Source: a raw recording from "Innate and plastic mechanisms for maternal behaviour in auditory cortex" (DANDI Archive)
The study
Pups away from the nest emit ultrasonic distress calls, and virgin females can learn to retrieve them while co-housed with a mother and litter. The authors imaged calcium in excitatory or inhibitory auditory cortex neurons of female mice during tones, pup calls and calls morphed to be faster or slower.

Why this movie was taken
It is one of many recordings made at baseline and around first retrieval, with retrieval tested every 12 hours, to follow cortical responses over co-housing. Mouse NV47 (C57BL/6), a co-housed virgin, was imaged in vivo 24 h before she first retrieved. Tempo-morphed pup calls (changed interval between syllables) were played; sound times are not stored, so brightening cannot be tied to a particular call. One grey two-photon panel shows a calcium indicator (type not recorded) in inhibitory neurons; cells brighten as calcium rises with firing. The clip is an excerpt, raw frames 715-948 of 1220, about 0.26 s apart, lasting 58.62 s. A 5-frame running mean (1.3 s) and slight smoothing blur fast events; fine flicker is photon noise. Motion and bleaching are uncorrected, contrast is fixed, scale is unknown, and the view may be rotated or mirrored.

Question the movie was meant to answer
Do inhibitory neurons respond during calls of different tempo at this stage of co-housing, and if so, which cells and how?

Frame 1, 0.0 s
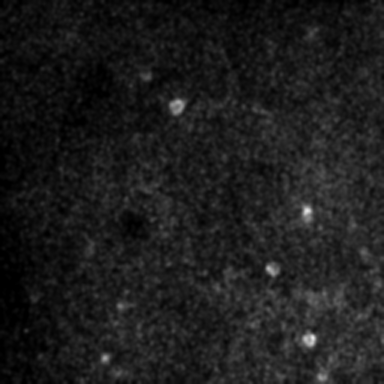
The inhibitory interneurons of this virgin female's auditory cortex release GABA onto nearby excitatory cells and onto each other, shaping how strongly and how precisely in time the circuit follows sound. In other work on auditory cortex, fast-spiking parvalbumin cells follow sound onsets closely while somatostatin cells act later and more broadly; the indicator here does not separate these types. When an interneuron fires, calcium enters through voltage-gated channels and the indicator brightens, outlasting the spikes. The experiment plays pup calls with altered syllable intervals to ask whether these cells respond across tempos a day before she first retrieves, when inhibition may still be adjusting to calls she is hearing in the nest.

At this moment only a handful of somata stand out, as expected for a sparse minority population. Two of the brightest have a rim around a darker centre, suggesting indicator in the cytoplasm and largely kept out of the nucleus, as in healthy cells. Several fainter cells and a weak haze, probably dendrites and axons, lie between them, and the dark gaps are probably blood vessels. One frame cannot separate high calcium from high indicator expression or better focus, so these bright cells are a starting reference, not yet evidence of firing.

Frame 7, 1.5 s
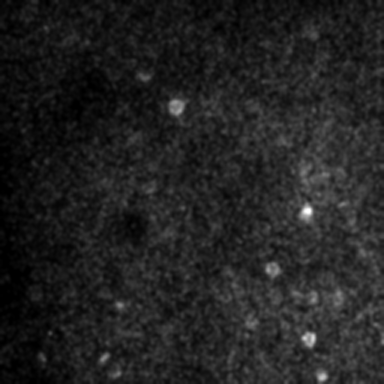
One interneuron on the more densely labelled side of the field probably begins to fire, within a broader wave of local activity. After a slight dip its soma brightens steadily from about 0.8 s, by roughly half at 1.5 s. The neuropil brightens across the whole field, by about 30% on the densely labelled side, where it is clearest beside this soma, and about 15% on the sparser side. If this is calcium, spikes are opening voltage-gated channels in the soma while dendrites and axons of many labelled interneurons are also active, as expected when shared input, perhaps a call, recruits local inhibition. The smoothing hides how sharp the onset was.

A small soma just beyond the cluster's lower margin rises too, while the rimmed soma at that margin and the large rimmed cell far away hold nearly steady. A broad drive therefore seems to reach few somata strongly. A small shift of the brain through the focal plane remains an alternative, because the brightening soma changes outline, but it would have to lift neuropil everywhere and spare the rimmed somata. A decay back to baseline would further favour firing.

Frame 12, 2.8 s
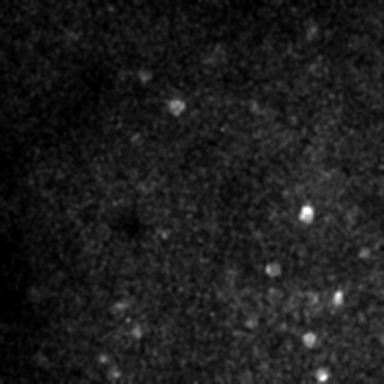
A second interneuron, lower in the same densely labelled cluster, probably fires in the wake of the neuropil wave. Its soma goes from a faint patch to a bright, compact body, mostly between 1.8 and 2.3 s, then climbs slowly to 2.8 s. The first candidate reaches about twice its starting brightness near 2.6 s while broadening, and the small soma beyond the cluster's lower margin more than doubles by 2.8 s. Three cells peaking within about 0.3 s of each other suggests shared drive.

That drive is selective, because the rimmed soma at the lower margin and the large distant cell dim slightly. These opposite changes also fit a small depth shift, which could add to the rises. It explains less well why the neuropil peaks first, at about 1.8 s, and is nearly back to its starting level by 2.8 s while the three somata are at their brightest.

That order is expected if the input was brief and thin dendrites and axons clear calcium faster than cell bodies, or if somatic spiking outlasted the shared input.

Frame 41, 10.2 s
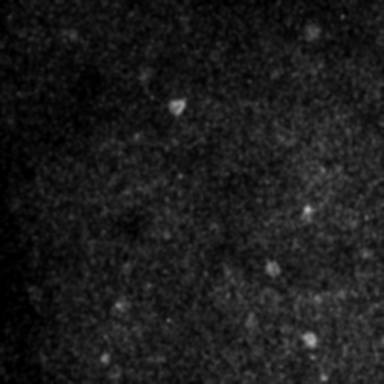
The first candidate interneuron, its neighbour and the small soma beyond the cluster now look like cells that fired together twice and are recovering. The first soma dips until about 3.6 s, regains nearly its full brightness between 4.6 and 5.4 s, then dims steadily to a small remnant by 10.2 s. The slow fall probably means that spiking stopped or slowed, letting pumps and buffers clear calcium while the indicator released it.

The second candidate drops to a faint patch by 4.1 s, recovers weakly around 5 s and has faded by about 7.7 s; the small soma shows a second, lower hump at about 5.6 s. The three cells therefore follow one another's time course at different strengths, as expected if they share input but differ in how strongly they respond. The neuropil does not surge again, so the second hump may be renewed spiking in few cells.

The soma between the first candidate and the cluster's lower margin holds nearly its brightness, and the lower rimmed soma dims only early. A depth shift would need to act on three cells and spare these, so firing is the better reading. Without sound times, none of this can be called a call response.

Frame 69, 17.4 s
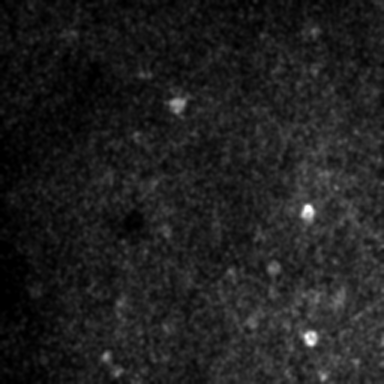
Two interneurons, the first candidate and the soma at the cluster's lower margin, probably fire within about a second of each other. Both change only slowly until about 16.1 s, then rise clearly by 17.4 s, the first candidate most, to about twice its resting level. The soma between them stays dim, so few somata are recruited, although the neuropil also rises modestly, mainly on the densely labelled side. Shared excitatory input, or a brief release from inhibition by other interneurons, could let spikes open calcium channels in both, but chance overlap is also possible, and the averaging hides which led.

The first candidate's second large rise, at the same position, strengthens the case that it is an active cell. The lower soma brightens in its rim while keeping a dark centre, as expected for cytoplasmic calcium. A thin process comes into view near it as the haze rises, consistent with an active neurite, though a small depth shift could also reveal one. Whether both somata now decay together will help test firing.

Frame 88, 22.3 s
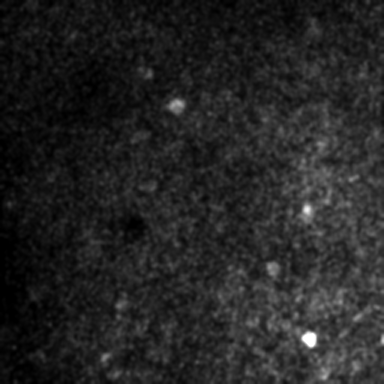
The two interneurons that rose together now separate, and the lower soma probably fires a second, stronger burst without the first candidate. Both first decay from about 18.2 to 20.7 s, the first candidate further, at nearly fixed positions, as expected when calcium clears after spiking stops. Between 21.5 and 22.3 s the lower soma then jumps by more than half to its brightest so far, while the first candidate recovers only slightly and the soma between them rises little above the haze around it. Their shared rise therefore does not mean fixed coupling; each cell probably has its own inputs or threshold.

The lower soma does have company. A soma cut by the edge of the view, level with it, more than doubles in the same interval, and the neuropil brightens across the field, most strongly on the densely labelled side. This is consistent with calcium entering many dendrites and axons during shared drive that few somata turn into strong firing. The thin process near the lower soma fades and returns with the rise, as it appeared at the earlier one, so it is probably an active neurite, although a repeated depth shift is possible.

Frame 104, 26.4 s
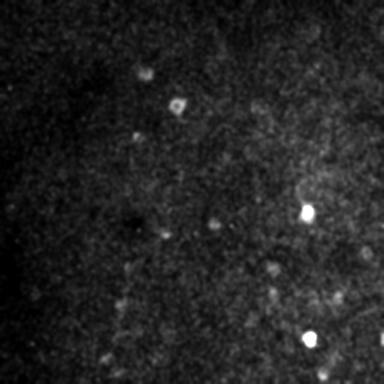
Inhibitory activity spreads from a few cells to a larger group. The lower interneuron holds high calcium for about four seconds, so it probably keeps firing or clears a large load slowly; its soma is clipped, hiding any partial decay. The soma at the edge of the view stays high alongside it, with two peaks near 23.0 and 25.3 s. A small soma on the sparsely labelled side rises about threefold between 23.3 and 24.8 s and is nearly back by 26.4 s, a compact, transient event that probably marks another responder.

The first candidate stays low until about 24.3 s, brightens modestly by 25.1 s, then fills out to a saturated body by 26.4 s. With its steep step, the second candidate and at least five small somata across the field brighten together between 25.6 and 26.4 s. A depth shift could bring cells into focus like this, but the established somata keep their positions and no matching set of cells vanishes. Recruitment by common input, or by release from inhibition, is therefore the better reading.

The neuropil haze stays near its peak until about 25.6 s, then falls around the lower cell just as this group rises. The broad drive that accompanied the lower cell therefore differs in timing from whatever recruited the group.

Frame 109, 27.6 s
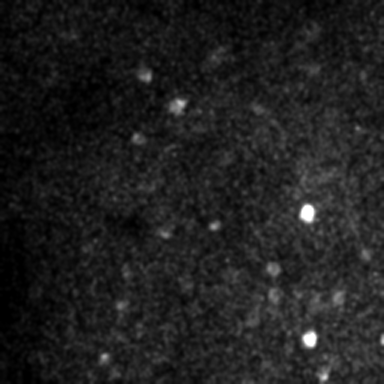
The newly recruited group peaks and begins to recover while the two strongest interneurons stay loaded. The second candidate and the small somata across the field are brightest near 26.9 s, with the first candidate peaking at about 27.1 to 27.4 s, then most of them dim by 27.6 s. Their common peak suggests one brief input shared by several interneurons. The first candidate stays saturated with nearly the same outline, probably because it is still firing or has a large load to clear, although clipping would hide a modest fall. The lower interneuron, by contrast, is already declining slowly from its plateau and takes no part in the new rise, so the two overlap without showing that they share a drive.

A faint curved process, probably a dendrite, seems to leave the first candidate's soma at first, then fades together with the surrounding neuropil haze, mostly after 26.9 s. Thin neurites can clear calcium faster than a soma because of their high surface-to-volume ratio. A depth drift could carry the process and the small somata out of focus together, and cannot be fully excluded.

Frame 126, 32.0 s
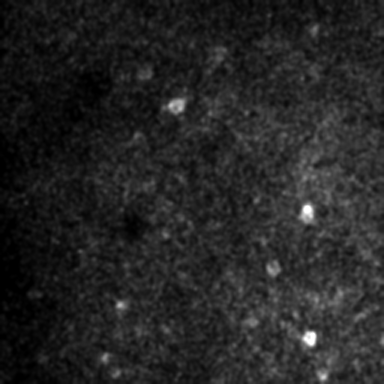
The two most active interneurons separate again: the lower one clears calcium early and then probably fires anew, while the first candidate recovers slowly. The lower soma falls from saturation to a moderately bright rim around a dim centre by about 29.9 s, stays low until 31.2 s, then brightens again by 32.0 s. The first candidate stays clipped longer and loses brightness mainly from one end of its soma, as in its first decay. Its lag could reflect longer firing, a larger calcium load or more indicator buffering calcium.

The soma between them probably has a modest event of its own. It brightens by about half between 28.2 and 29.2 s, holds to about 30.5 s, then fades as the lower cell rises, so its activity falls in the lower cell's trough.

The neuropil rises across the field with the lower cell's last step, as at 22.3 s, and the thin process nearby is visible again. This fits shared drive to many neurites. The small soma on the sparse side, which was active near 24.8 s, also begins to brighten at 32.0 s. The small somata recruited near 26.9 s fade meanwhile, as cleared calcium or a change of focus would produce.

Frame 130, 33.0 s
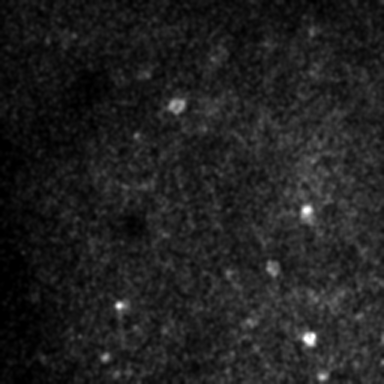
A third interneuron joins briefly as the lower one reaches the peak of its latest event. The small soma on the sparsely labelled side rises to about three times its resting brightness by 32.8 s, above a faint process that is probably its own neurite. It fired with the same size and compact shape near 24.8 s, again while the lower cell and the neuropil were high, so it is a convincing repeated responder. It probably receives part of the same broad drive, with a slightly later peak.

The lower soma stays saturated at the same position, fullest around 32.3 to 32.8 s and somewhat less so at 33.0 s, so its spiking has probably stopped or slowed. The first candidate takes no part and keeps recovering. The dimmer end of its soma fades further while the other end stays bright. Cytoplasmic calcium should even out across a soma within this time, so the persistent asymmetry more likely reflects uneven indicator or a tilted optical section than local clearance.

The neuropil haze and the thin process near the lower soma weaken mostly after 32.5 s, ahead of that soma. Faster calcium clearance in thin neurites would explain this.

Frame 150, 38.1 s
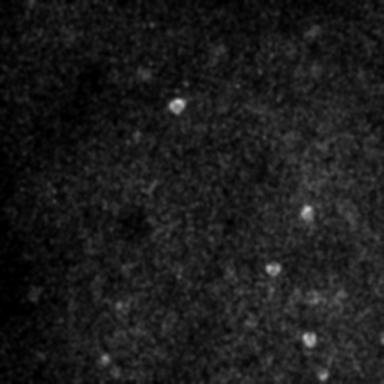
The two strongest interneurons move into a quieter phase, clearing most of their calcium in two steps. By 33.8 s the lower soma and the first candidate leave saturation or near-saturation while the neuropil haze weakens. Both are dim around 34.3 s, recover partly between 35.6 and 37.1 s at unchanged positions, then dim again by 38.1 s. The partial recovery is probably a weak burst in each cell, small beside their earlier events. The haze also returns slightly around 35.3 s, which fits modest shared drive.

The small soma on the sparse side falls to about half its peak by 33.8 s, rises weakly again from about 34.8 to 35.6 s, then returns to rest. A drop followed by a smaller event in step with the haze fits calcium clearing and renewed firing better than lost focus.

The soma between the active pair becomes the exception to the quiet. It brightens by about two thirds between 34.3 and 35.6 s and holds most of that gain to 38.1 s while both neighbours fade. It is probably firing at a modest steady rate, although its changing rim leaves some room for a focus effect.

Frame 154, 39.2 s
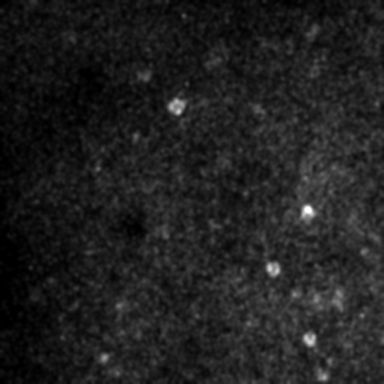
The first candidate interneuron probably starts another burst, and the quiet phase ends for several of its neighbours too. Its soma stays moderately bright until about 38.7 s, then one end climbs to saturation by 39.2 s without moving, consistent with new spikes opening calcium channels. The end that brightens most is the one that stayed bright during earlier decays, which fits uneven indicator or a tilted section scaling one calcium rise across the soma.

The second candidate roughly doubles from its low level over the same half second, and the middle soma, already raised, brightens further. The neuropil rises across the whole field from about 38.9 s. These joint changes point to shared drive reaching a subset of cells. The lower interneuron hardly changes, although its earlier bursts usually came with a neuropil rise, so this drive probably engages different cells, or the lower cell is being held back.

A depth shift could add to the first candidate's jump, since small patches also sharpen below the middle soma.

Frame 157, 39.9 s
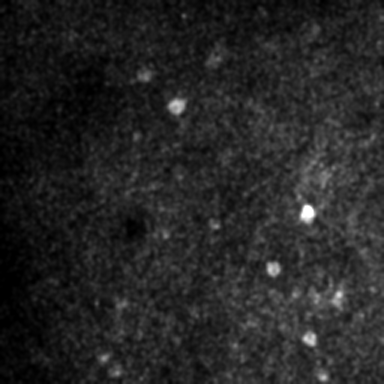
Several interneurons now load calcium together, led by the first candidate. Its soma stays in place while saturation spreads from the brighter end across most of the cell body by 39.9 s. The dimmer end rising too supports one soma-wide calcium rise scaled by uneven indicator or a tilted section. The 1.3 s averaging stretches this climb, so the real onset was probably sharper.

The second candidate, between the middle and lower somata, brightens steadily to nearly four times its level before the burst. The middle soma reaches its highest level so far near 39.7 s, about half above its already raised level, with its dark centre filling in, and starts to fall by 39.9 s. Small somata on the sparse side and the large distant cell brighten as well. The second candidate and some of these small somata also rose with the first candidate near 26.9 s, so this may be a loose group of cells that share input.

Neuropil strengthens across the field, and a faint strand points toward the first candidate, perhaps its own dendrite. The lower interneuron barely changes, so recruitment is broad but still selective. A depth shift could contribute, but it poorly explains a sustained rise in cells so far apart without others fading.

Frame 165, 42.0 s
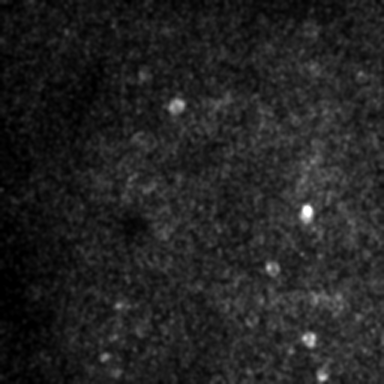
The first candidate interneuron probably passes the peak of its burst and begins to clear calcium, and the cells that rose with it recover faster. Its soma is fullest around 40.2 s and remains saturated until about 41.2 s, then loses brightness at its dimmer end by 42.0 s while the other end stays clipped, the same order as in its earlier decays. That repeat supports one soma-wide calcium signal seen through uneven indicator or a tilted section, although clipping hides when the fall really began.

The second candidate fades steadily into a diffuse patch by 42.0 s, and the middle soma dims by about a third and regains its dark centre. Their shorter events suggest briefer spiking or smaller calcium loads than in the first candidate. The small soma beyond the lower cell does the opposite, climbing to a peak near 41.7 s before it slips, so it is recruited later or separately.

The neuropil stays near its plateau until about 41.7 s and declines only slightly, so broad input may continue even as these somata recover. A strand aimed at the first candidate sharpens near 40.7 to 41.0 s and then blurs; it may be a dendrite, seen as it clears or drifts through focus. The lower interneuron shows no new burst.

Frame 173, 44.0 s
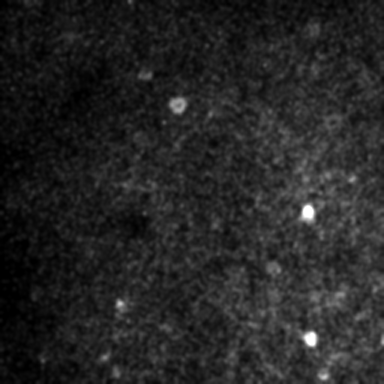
The lower interneuron probably starts a new burst, so both repeatedly active cells again hold high calcium. Its soma changes little until about 43.0 s, brightens by 43.5 s, then saturates by 44.0 s without moving. The lost dark centre may be clipping and blur from bright cytoplasm, so it need not mean calcium entered the nucleus. The soma at the edge of the view rises slightly with it, and the small soma on the sparse side begins another event, doubling between 43.0 and 44.0 s. That soma also rose with the lower cell and the haze near 24 and 32 s, so a recurring shared drive becomes more likely.

The first candidate does not complete the decay I inferred at 42.0 s: its brightest part stays clipped and the soma looks fuller by 43.8 to 44.0 s. Renewed or continuing spikes probably offset clearance. The lower cell joined nearly five seconds after that cell's burst began, which favours separate inputs or thresholds, though a later shared drive could have reached both.

Neuropil strengthens again across the field, consistent with active neurites. The middle soma keeps fading to a low level, probably the tail of its own event.

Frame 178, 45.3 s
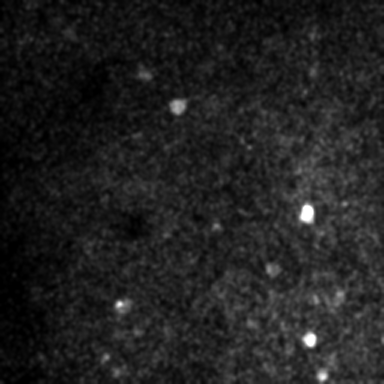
Both active interneurons keep their calcium high, and two smaller cells now fire with them. The small soma on the sparse side peaks near 44.8 s at about three times its resting level, its third event of this size, and shows its whole body beside the usual bright spot. The small soma just beyond the lower cell brightens by more than half and becomes compact by 45.3 s. It has risen to a similar level before, near 2.8 s, so it too is probably an active interneuron.

The first candidate is probably still firing: its soma stays in place while saturation spreads into the dimmer end by about 44.8 s and holds there to 45.3 s, confirming that the decay I inferred at 42.0 s was interrupted. The lower soma stays clipped but its saturated area shrinks slightly after 44.5 s, so its burst has probably peaked.

The neuropil haze weakens across the field, mostly after 44.8 s, while these somata stay bright. Broad drive to many neurites may have ended, with thin processes clearing first, as after several earlier events. Some depth change could sharpen the small cells, but it would not easily give the same soma three similar transients.

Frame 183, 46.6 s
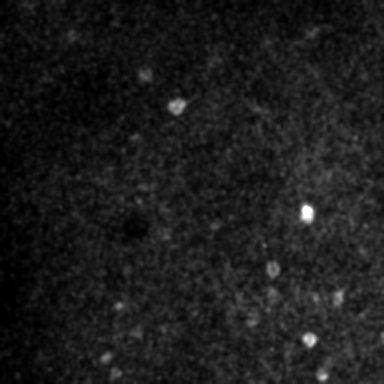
The lower interneuron has probably ended its burst and is clearing calcium, while the first candidate remains heavily loaded. The lower soma leaves saturation between 45.6 and 45.8 s and becomes a bright rim around a dimmer centre by 46.1 s without moving, which confirms the decay that seemed to be starting at 45.3 s. The returning dark centre supports blur and clipping, rather than nuclear calcium, as the reason it looked solid. The first candidate stays clipped and shrinks only slightly at its dimmer end by 46.6 s, so spiking may be slowing there. The pair again recover on separate schedules.

The small soma on the sparse side falls almost to its resting level by 46.6 s, in step with the lower cell, as expected if calcium clears after a shared drive ends. The small soma beyond the lower cell dims only gradually. The second candidate becomes more compact and slightly brighter, so it does not follow the lower cell. These opposite changes among neighbours fit separate firing, although a small depth shift could sharpen one soma while others fade.

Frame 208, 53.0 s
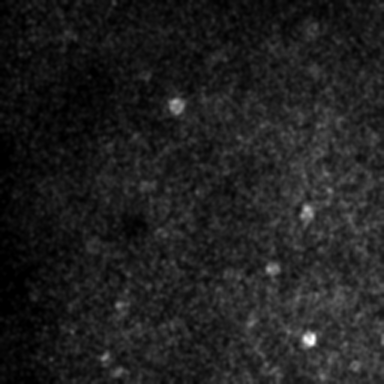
The first candidate interneuron finally ends its long burst and clears its calcium, while the lower one probably begins another. The first soma leaves most of its saturation by 48.6 s, brightens slightly at its brighter end around 49.7 s, perhaps from a few extra spikes, then fades to a dim remnant by 53.0 s without moving. The drop is fastest at first and slower later, as expected when pumps clear a load no longer being renewed.

The lower soma dims gradually until about 50.2 s, stays low until about 52.2 s, then rises to near saturation by 53.0 s, while the middle soma does not. The neuropil haze strengthens with that step, as at 22.3 and 32.0 s, so this cell's bursts tend to coincide with broader local drive.

The second candidate has a smaller event of its own near 51.2 s, before the haze rises, and is dim again by 53.0 s. The small soma beyond the lower cell also fades over this time. Neither joins the lower cell's step. A depth shift may accompany it, because another small profile appears nearby, so focus could add to the rise.

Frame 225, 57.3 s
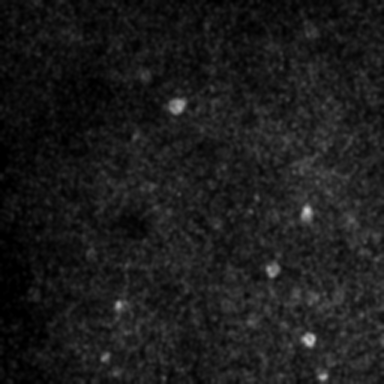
Both repeatedly active interneurons complete overlapping but staggered calcium events, probably new bursts followed by clearance. The lower soma climbs further into saturation, peaking near 54.0 s, then falls back to a rim around a dimmer centre by 57.3 s. The first candidate rises from its dim remnant from about 53.8 s, peaks near 55.8 s, stays clipped at its brighter end until about 56.6 s, then dims. Its peak comes nearly two seconds after its partner's, which fits shared drive read out through different thresholds or firing durations, but also separate inputs.

The neuropil haze strengthens until about 54.5 s and is already fading at 55.3 s, while both somata remain bright. A broader volley onto local neurites, ending before somatic calcium cleared, would explain that order.

Other cells join unequally. The second candidate and the small soma beyond the lower cell rise modestly with the haze, and the small soma on the sparse side doubles later, near 56.3 s. The middle soma hardly brightens, so recruitment stays selective. Some change of focus may sharpen these small cells, but their different peak times fit firing better.

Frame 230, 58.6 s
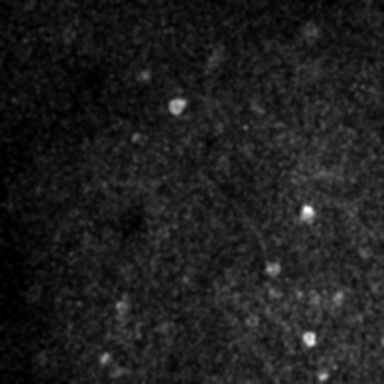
Both repeatedly active interneurons probably start to fire again before their calcium has cleared, this time nearly together. The first candidate brightens from its persistently brighter end, which is saturated by about 58.1 s, while the lower soma climbs more gradually and its dark centre partly fills by 58.6 s. Neither moves. The second candidate also brightens from a faint level, but the soma between the pair does not follow, so recruitment stays selective. The near-common onset fits shared drive, and the neuropil strengthens by about a tenth, less than in the earlier joint events.

Depth change is a rival here, because a thin process appears beside the middle soma as its outline degrades and an elongated profile emerges near the large distant cell, which also brightens.

Over this excerpt, two interneurons show the strongest repeated events, and several weaker cells fire with one or the other, so activity is partly coordinated. Whether call tempo drives it cannot be judged without sound times.

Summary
Inhibitory interneurons release GABA onto excitatory cells and onto each other, setting the strength and timing of cortical responses. Their spikes admit calcium, which brightens the indicator until pumps clear it. Here two interneurons in the densely labelled cluster gave the largest repeated events, and several weaker cells fired too. A field-wide neuropil wave at about 1.8 s was followed by the first candidate, the second candidate and a small soma beyond the lower cell. The first and lower cells rose near 17 s. From 22 s the lower cell, a soma at the edge of the view and the neuropil surged, and a small soma on the sparse side fired near 24.8 s. The first candidate and at least six weaker cells then peaked together at about 27 s. The lower cell and the sparse-side soma fired again near 32.5 s. The first candidate held a long event from 39 to 48 s, joined near 40 s by the second candidate and the middle soma, and near 44 s by the lower cell and sparse-side soma. Staggered events followed at 53 to 57 s, and both main cells were rising at 58.6 s. The neuropil repeatedly rose across the field, most closely with the lower cell. The tissue barely moved sideways, but small depth shifts cannot be excluded.

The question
The movie answers only partly. It shows calcium activity in several inhibitory neurons 24 h before first retrieval: the two strong cells, the second candidate, the sparse-side soma (three similar threefold transients near 24.8, 32.8 and 44.8 s), the middle soma (peak at 39.7 s) and others. The compact, transient changes at fixed positions favour firing over drift. Activity was partly coordinated, with different cells joining different events. Whether calls evoked any event, or whether tempo mattered, is not answered: sound times are missing, clipping hides peaks, and one excerpt cannot show a change with co-housing. Field-wide waves could also reflect arousal or movement, which alter activity of individual auditory cortex interneurons in other work (PMC10216262).

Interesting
Two loose groups may exist. The first candidate varied with the second candidate, the small soma beyond the lower cell and a small distant soma (correlations 0.69 to 0.78), whereas the lower cell varied with the edge soma and the neuropil (0.80 and 0.72). In another recording of the same cells at this stage, the first candidate again followed the second candidate and the distant soma (0.57 and 0.70) and the lower cell again followed the neuropil (0.67), but the other small cells kept less consistent partners. Shared input is my guess, with moderate confidence. Cross-correlation over all 1220 unsmoothed frames, with later typing for parvalbumin and somatostatin, would help.

The middle soma was active in the lower cell's troughs (about 29 to 30.5 s and 35 to 41 s), which could hint at reciprocal inhibition. Confidence is very low: the negative correlation is weak and no stronger than expected by chance. Paired recordings would test it.

Neuropil haze often faded before the bright somata. Brief synaptic volleys, or faster clearance in thin neurites, could explain this. Confidence is moderate, since soma clipping and possible focus changes also contribute. Faster imaging with sound and movement times, plus a calcium-independent reference label, could separate these.

